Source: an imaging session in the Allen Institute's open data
# Upper-layer visual cortex falls briefly quiet after an earned drop of water

The mouse in this session looks like a poor performer. It was meant to lick whenever a flashing picture changed, and it earned water for only 27% of the changes. In fact it noticed most of them. It ran fast and braked before licking, and more often than not its tongue arrived just after the deadline.

That habit made a natural experiment. On trials that were otherwise much alike, a fraction of a second decided whether water came. When it did, the excitatory cells that represent the picture lost about four fifths of their response for roughly two seconds, although the picture kept flashing and the eye stayed open. When it did not, they dipped for a single flash and carried on.

## The circuit and the experiment

Layer 2/3 of primary visual cortex receives visual input largely through layer 4, reshapes it with local excitation and inhibition, and passes the result to higher visual areas. Its pyramidal cells are known to fire rarely and selectively. They also receive signals about movement and arousal.

Here 457 excitatory cells were imaged 31 times a second in one plane, 175 µm deep and about 400 by 350 µm across, in a 136-day-old male mouse. The cells made the slow calcium indicator GCaMP6s. A "response" below is the new calcium signal that a flash adds, after allowing for what lingers from earlier flashes and for light from the neuropil, the surrounding mesh of axons and dendrites.

For an hour, one of eight natural images appeared for 250 ms every 750 ms. It repeated, typically about a dozen times, and then changed. A lick between 150 and 750 ms after the change earned water, and licking beforehand postponed the change. Occasionally a flash was left out, and a short film closed the session. The mouse had trained on other pictures and was meeting this set for the third time, so the images were no longer new but not yet overlearned.

Of the 457 cells, 129 (28%) responded reliably and selectively to repeats of an image. I call them image cells. All measurements come from this one session, and most leave out the first four minutes of the task, when the mouse mainly stood and licked. Other work and guesses are marked as such.

## 1. Most misses were detections that came too late

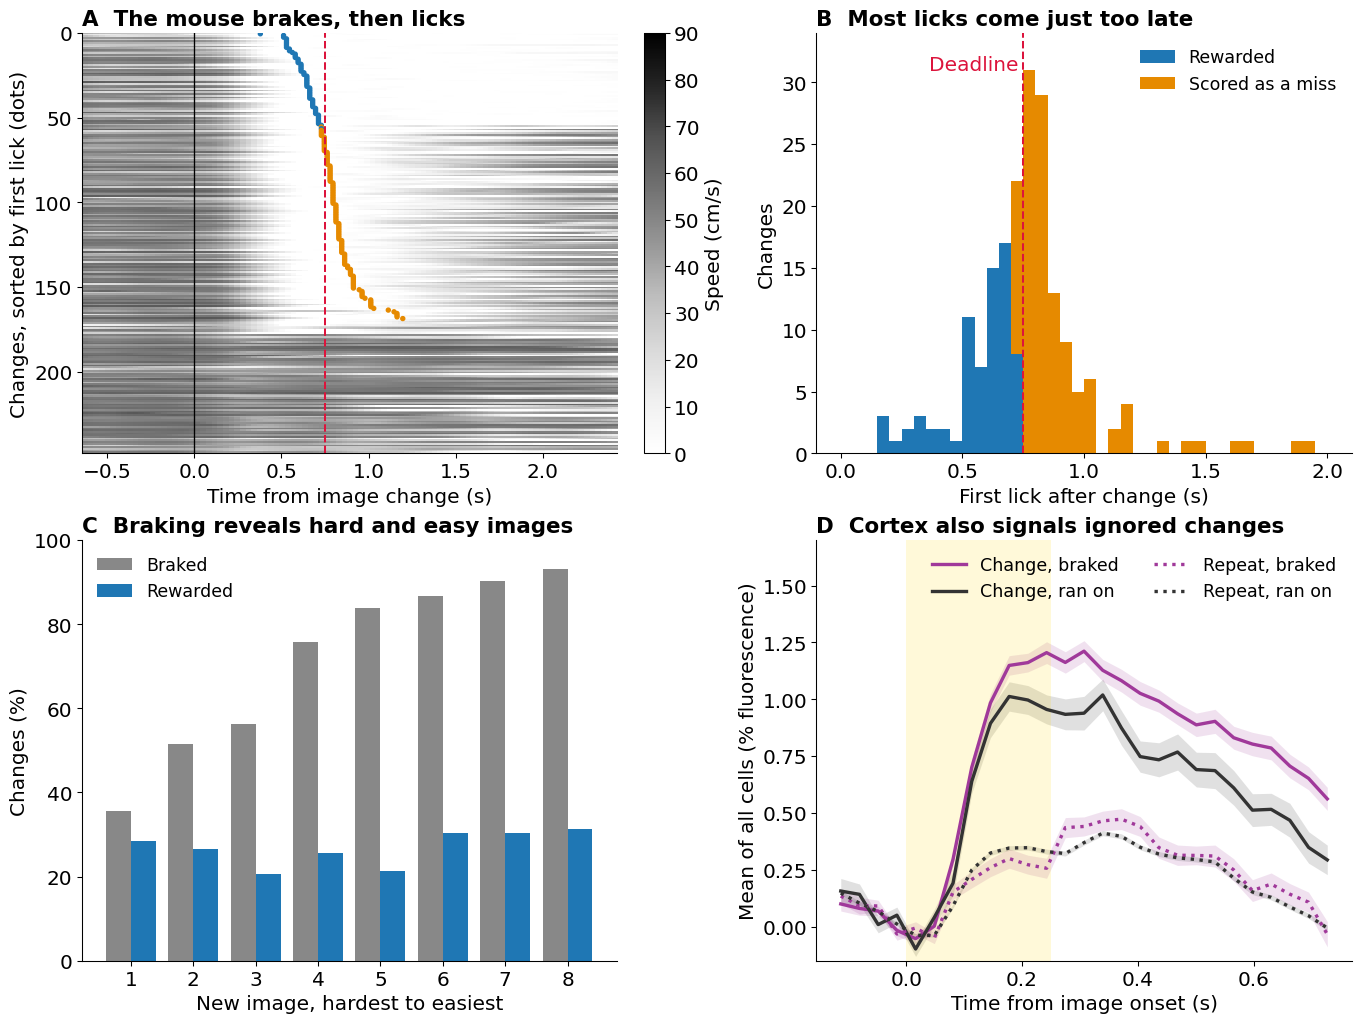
The mouse usually met a change running at about 50 cm/s. Of the 248 changes that found it running, it braked for 177 (71%), losing more than half its speed and usually stopping altogether (panel A). It braked for only 10% of comparable repeats. Slowing began about 170 ms after the new image appeared. Braking and licking formed one act: a lick followed within 1.25 s on 168 of the 177 braking trials, and on just one of the 71 trials where the mouse ran on.

The median lick came at 0.76 s, almost exactly on the deadline, which in practice fell about 20 ms before the line in panel B. Of 197 scored misses, 113 contained a lick within 1.25 s. The mouse was rewarded on 57% of changes in the slowest quarter of its running and on 12% in the fastest quarter. Some of the slow successes were probably guesses, since in 16 of the 72 rewarded trials it had slowed before the change.

Reward rate therefore hid what the animal saw. It was nearly flat across the eight images, at 21–31%, whereas braking ranged from 35% to 93% (panel C). The likely bottleneck was the half second it took to stop. Comparing cortical activity between scored hits and misses in this mouse would largely compare quick stops with slow ones.

## 2. Image cells are suppressed for about two seconds after an earned reward

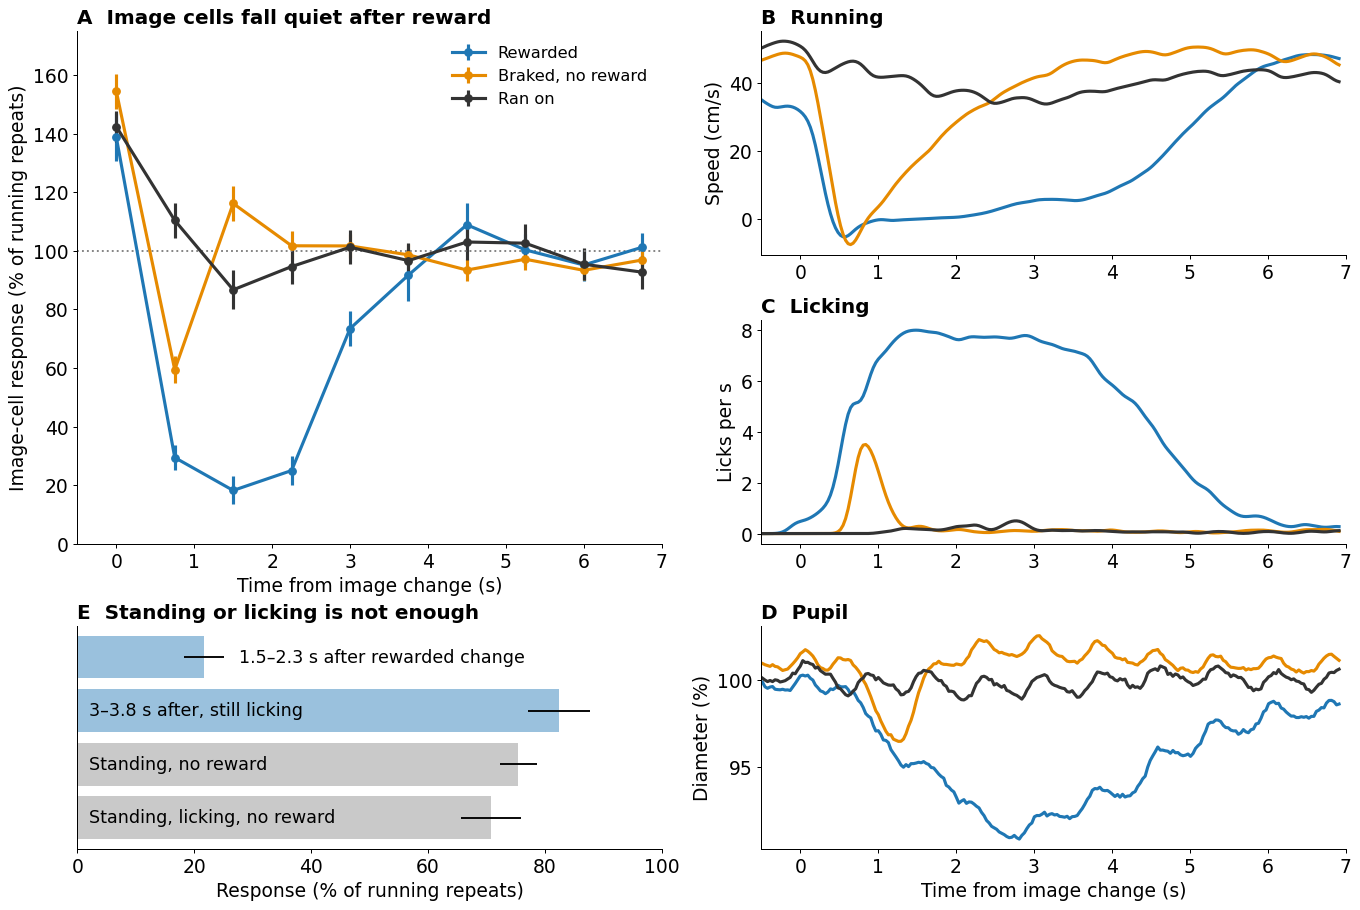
Take the image cells' response to an ordinary repeat during running as 100%. On the flashes 1.5 and 2.25 s after a rewarded change, it was 22%. After braking that earned nothing, it was 109% (panel A).

The contrast held among trials that straddled the deadline. In 31 trials with a lick just in time and 62 with a lick just too late, the cells answered the change itself almost identically, at 149% and 154%. They then went to 14% and 109%.

The suppression was broad and dependable. It appeared in 116 of the 129 image cells, for all eight images and in both halves of the session. Responses fell below half on 87% of rewarded trials, against 9% of unrewarded stops. Only four of the 457 cells were significantly more active after reward, so no sizeable reward population took over. Information was lost too: the image could be identified from the population on 65% of these flashes, against over 99% after unrewarded stops.

Stopping explains only about a third of the fall. When the mouse stood without a recent reward, responses were 75%, and when it stood and licked a dry spout they were 71% (panel E). Dry licking was less vigorous than drinking, but the cells also recovered before the licking ended. Between 3 and 3.75 s after the change they were back to 82%, while the mouse still licked seven times a second and barely crept forward (panels B and C). By then the drop may have been gone.

Water was not always enough, however. The task opened with five free drops, of 5 µl rather than the usual 7. The mouse licked just as fast for these, yet responses stayed at a median of 86% and never fell below half. Five trials cannot show whether the drops' size, their being unearned or the animal's early state made the difference. Responses were also low without water, at 36%, during three opening minutes when the mouse stood with a small pupil and one image repeated over 200 times.

After earned rewards the pupil narrowed by about 8% (panel D), yet unrewarded flashes matched for pupil size gave about 90%, and those matched for gaze gave full responses. Brain movement is harder to dismiss entirely. The tissue slid about 3 µm during drinking and returned as the responses recovered. Larger slides went with deeper suppression, and the free drops brought only about 1 µm. However, slides of the full size without reward left responses at 80%. The neuropil, which should be insensitive to small shifts of focus, also lost about three quarters of its flash response.

Other work points the same way. In electrical recordings from mice doing this task, 86% of reward-modulated neurons in primary visual cortex were suppressed, and across visual areas the suppression was concentrated in layer 4 and in narrow-spiking cells (Frontiers in Behavioral Neuroscience, PMC13752079). Pupil size is also known to follow noradrenergic and cholinergic input to cortex (Nature Communications 2016, PMC5105162).

My guess is that drinking briefly withdraws this arousing input, or weakens the visual drive arriving from below. The responses returned about when the pupil stopped narrowing, which fits a lapse in arousal that the pupil reports with a lag. The session cannot separate the value of the water from the movements of drinking and swallowing it.

## 3. Early cells mark the change, and late cells keep reporting the image

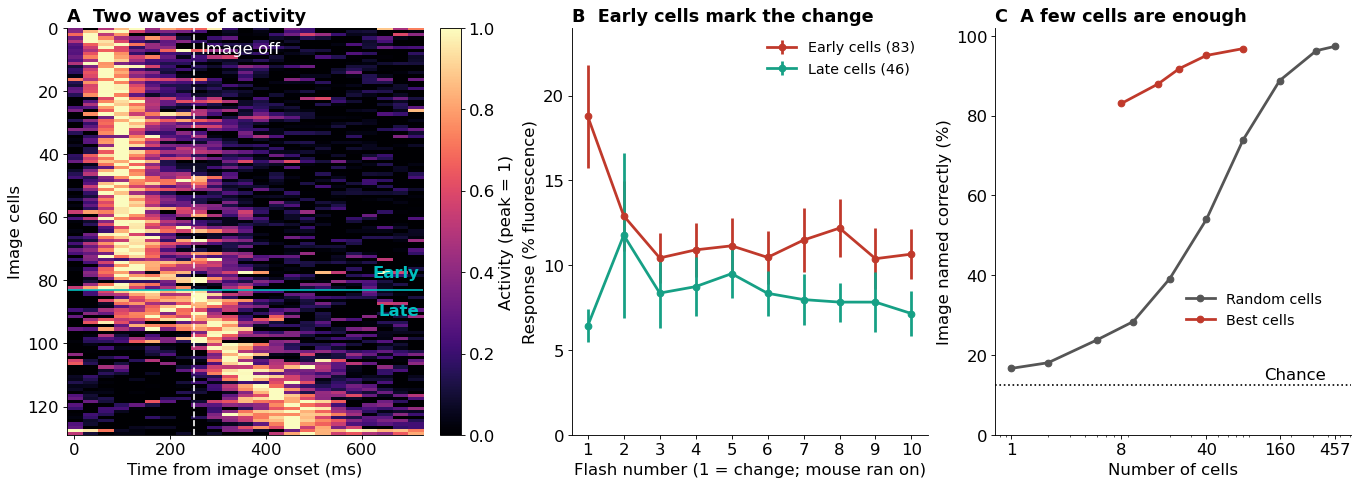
Each flash set off two waves of activity (panel A). In 83 early cells, activity peaked together at about 100 ms. In 46 late cells the peaks were spread from 190 to 550 ms, with a median of 320 ms, so most came after the picture had gone. Timing was a stable trait: 91% of cells fell in the same group on a separate set of flashes. Every image had both early and late cells.

The groups treated repetition differently. Early cells responded 1.9 times as strongly to a change as to the seventh to tenth showing. For late cells the ratio was 0.8, not reliably different from one. Among early cells, 38 weakened significantly with repetition and one strengthened. Among late cells, five weakened and 11 strengthened. The exact ratios depend on how the indicator's slow decay is treated, ranging from 1.3 to 2.7 for early cells and from 0.4 to 1.3 for late cells. The difference between the groups is firm; growth in the late cells is less certain.

Braking did not create the difference, because it remained when the mouse ran straight through the change (panel B). On those trials early cells completed their adaptation by the third flash. Behaviour did exaggerate it elsewhere. Across all image cells, the second flash gave 110% if the mouse ran on, 59% if it braked in vain and 29% if it drank. Averaged together, these trials would suggest a deep adaptation followed by a rebound, and much of that shape would be the animal's own doing.

A pause restored the early cells in part. After one omitted flash their next response was 35% larger (15–60%, depending on the indicator's decay), while the late cells' was about unchanged. Input synapses that tire with use and recover with rest are one possible cause. Modelling of this task has shown that such synapses can supply the memory needed to detect a change (PLoS Computational Biology 2021, PMC8480767). Late cells may be responding to the picture's disappearance, or firing as the inhibition recruited by its onset wears off. With only one flash duration, those possibilities cannot be told apart.

## 4. A handful of cells carries each picture

Each image had only 11 to 21 image cells. The median image cell gave its second-best picture about a fifth of the response it gave its best. On a typical repeat, five or six of the 457 cells produced a detectable calcium event, and on a change about 11 did. Forty-four cells supplied half of all events during the task, and just 16 supplied half of their summed size. Cells that preferred the same image were scattered, lying no closer together than other pairs.

This thin activity was highly informative. The whole population identified the image on 97% of held-out flashes, where chance is 12.5%. Eight well-chosen cells, one per image, reached 83%, and 40 reached 95%. Cells picked at random needed far greater numbers: 80 gave 74% and 160 gave 89% (panel C above). The information also arrived quickly. A new image could be named 54% of the time at about 80 ms and 87% of the time at about 110 ms, some 60 ms before the mouse began to slow.

The other cells were neither empty of information nor unresponsive. Together they still identified the image on 75% of flashes, although some of that may be leftover neuropil signal. During the film, 42% of them responded reliably, and event activity across the population was 2.4 times its task level. The pupil was wider then, so arousal may have contributed. The simplest reading is that these cells have high thresholds and specific tastes, which eight still pictures seldom satisfy.

## 5. The cortex registered the changes that the mouse ignored

Braking gives a fair test of whether behavioural failures begin in this circuit. Mostly they did not seem to. The population identified the new image correctly on all 71 changes that the mouse ran through. Between about 65 and 160 ms, before braking began, mean activity was 1.9 times the repeat level for ignored changes and 2.2 times for those that prompted braking. The gap from repeats looks wider in panel D of the first figure, which makes no allowance for calcium still fading from the previous flash.

The small difference between ignored and noticed changes was real. It survived allowing for the old and new images, speed, pupil size and time in the session. But it was a weak predictor: for the same image, a braking trial had the larger response only 61% of the time, where chance is 50%. The particular pattern of cells that best distinguished changes from repeats was equally strong on both kinds of trial. And when the mouse braked for a mere repeat, early activity was no higher than usual, so these false alarms were not preceded by a false change signal here.

The mouse's errors were also lopsided. It caught 11 of 31 changes to its hardest image, but 32 of 33 changes away from that image. Such asymmetry is known in this task and has been attributed to adaptation (PMC8480767). These cells offered little support for that account. Across the 56 possible transitions, their mean response barely tracked braking (rank correlation 0.11), and image pairs with similar activity patterns were not reliably harder.

The neuropil tracked braking somewhat better: 0.29 before the mouse slowed, rising to about 0.5 once the movement itself could contribute. One guess, on this modest evidence, is that the decision draws on activity pooled over many more cells, which the neuropil reflects better than a few highly selective cells do.

## 6. Gaze shifts which of an image's cells respond

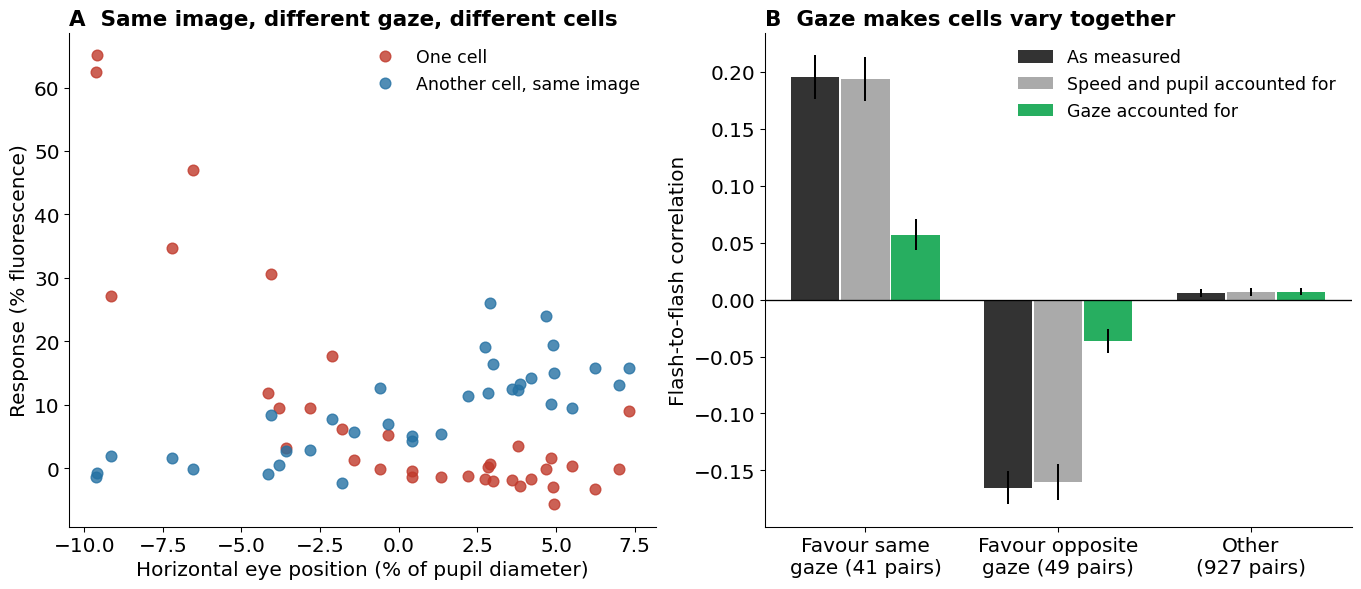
Cells that shared a preferred image did not behave as a single team. During running, their flash-to-flash fluctuations had an average correlation of only 0.005 to 0.05, depending on how much neuropil light is removed. That average concealed pairs that rose and fell together and others that took turns.

Part of this structure followed the eye. Horizontal eye position wandered over a range of about a sixth of the pupil's diameter. In 38 of the 129 image cells the response depended significantly on it, after allowing for time, speed and pupil size. Twenty-one favoured one direction and 17 the other. Panel A shows two clear examples, with one dot for each run of repeats. The effect was large: averaged over all image cells, responses on held-out trials were about 1.8 times as great in a cell's favoured third of eye positions as in the opposite third.

Among these gaze-sensitive cells, which made up about a tenth of the pairs, those favouring the same direction had a correlation of +0.20, and those favouring opposite directions had −0.17. Accounting for gaze shrank the values to +0.06 and −0.04, while accounting for speed and pupil size did almost nothing (panel B). Across all pairs sharing an image, accounting for gaze halved the number of strong correlations. The population carried enough of this signal to estimate eye position on held-out flashes, with a correlation of 0.69.

The probable mechanism is geometric. A small turn of the eye slides the picture across the receptive fields, moving an effective edge onto one cell and off another. Consistent with this, a cell's favoured direction for one image did not predict its favoured direction for another, and 35 cells remained gaze-sensitive after allowing for brain movement. A preprint on marmoset visual cortex attributes most shared variability to eye movements (PMC13738441). Here, some groups that might pass for internally wired assemblies were probably cells receiving the same shifted view. Weak fluctuations common to every cell may have been removed along with the neuropil signal, so this does not show that the cells are otherwise independent.

## 7. A missing flash produces mostly silence

When an expected flash was omitted, event activity fell to 37% of its usual level. Activity was significantly lower in 140 cells and higher in only six. The two strongest of those six already ramped up during ordinary grey intervals and were cut off by each new picture. An omission simply let the ramp continue.

Similar ramps are known in VIP inhibitory neurons when images are familiar, and are rare in excitatory cells (Garrett and colleagues, eLife 2020, PMC7043888). Release from image-driven inhibition would be enough to explain the examples here. In this third session with these pictures, the population showed no widespread signal of violated expectation.

## What the session adds up to

This patch of cortex names a picture within about a tenth of a second, and a few strongly selective cells are enough to do it. Its early cells respond more strongly when the picture changes, and its late cells carry the picture's identity into the blank that follows. It does both whether or not the mouse acts. Yet the same picture does not always produce the same activity. The direction of the eye raises or lowers the response of nearly a third of the image cells, and after an earned drop of water nearly all of them are turned down for three flashes. How general that suppression is, why the first free drops did not bring it on, and which pathway causes it are questions that one plane in one mouse cannot settle.

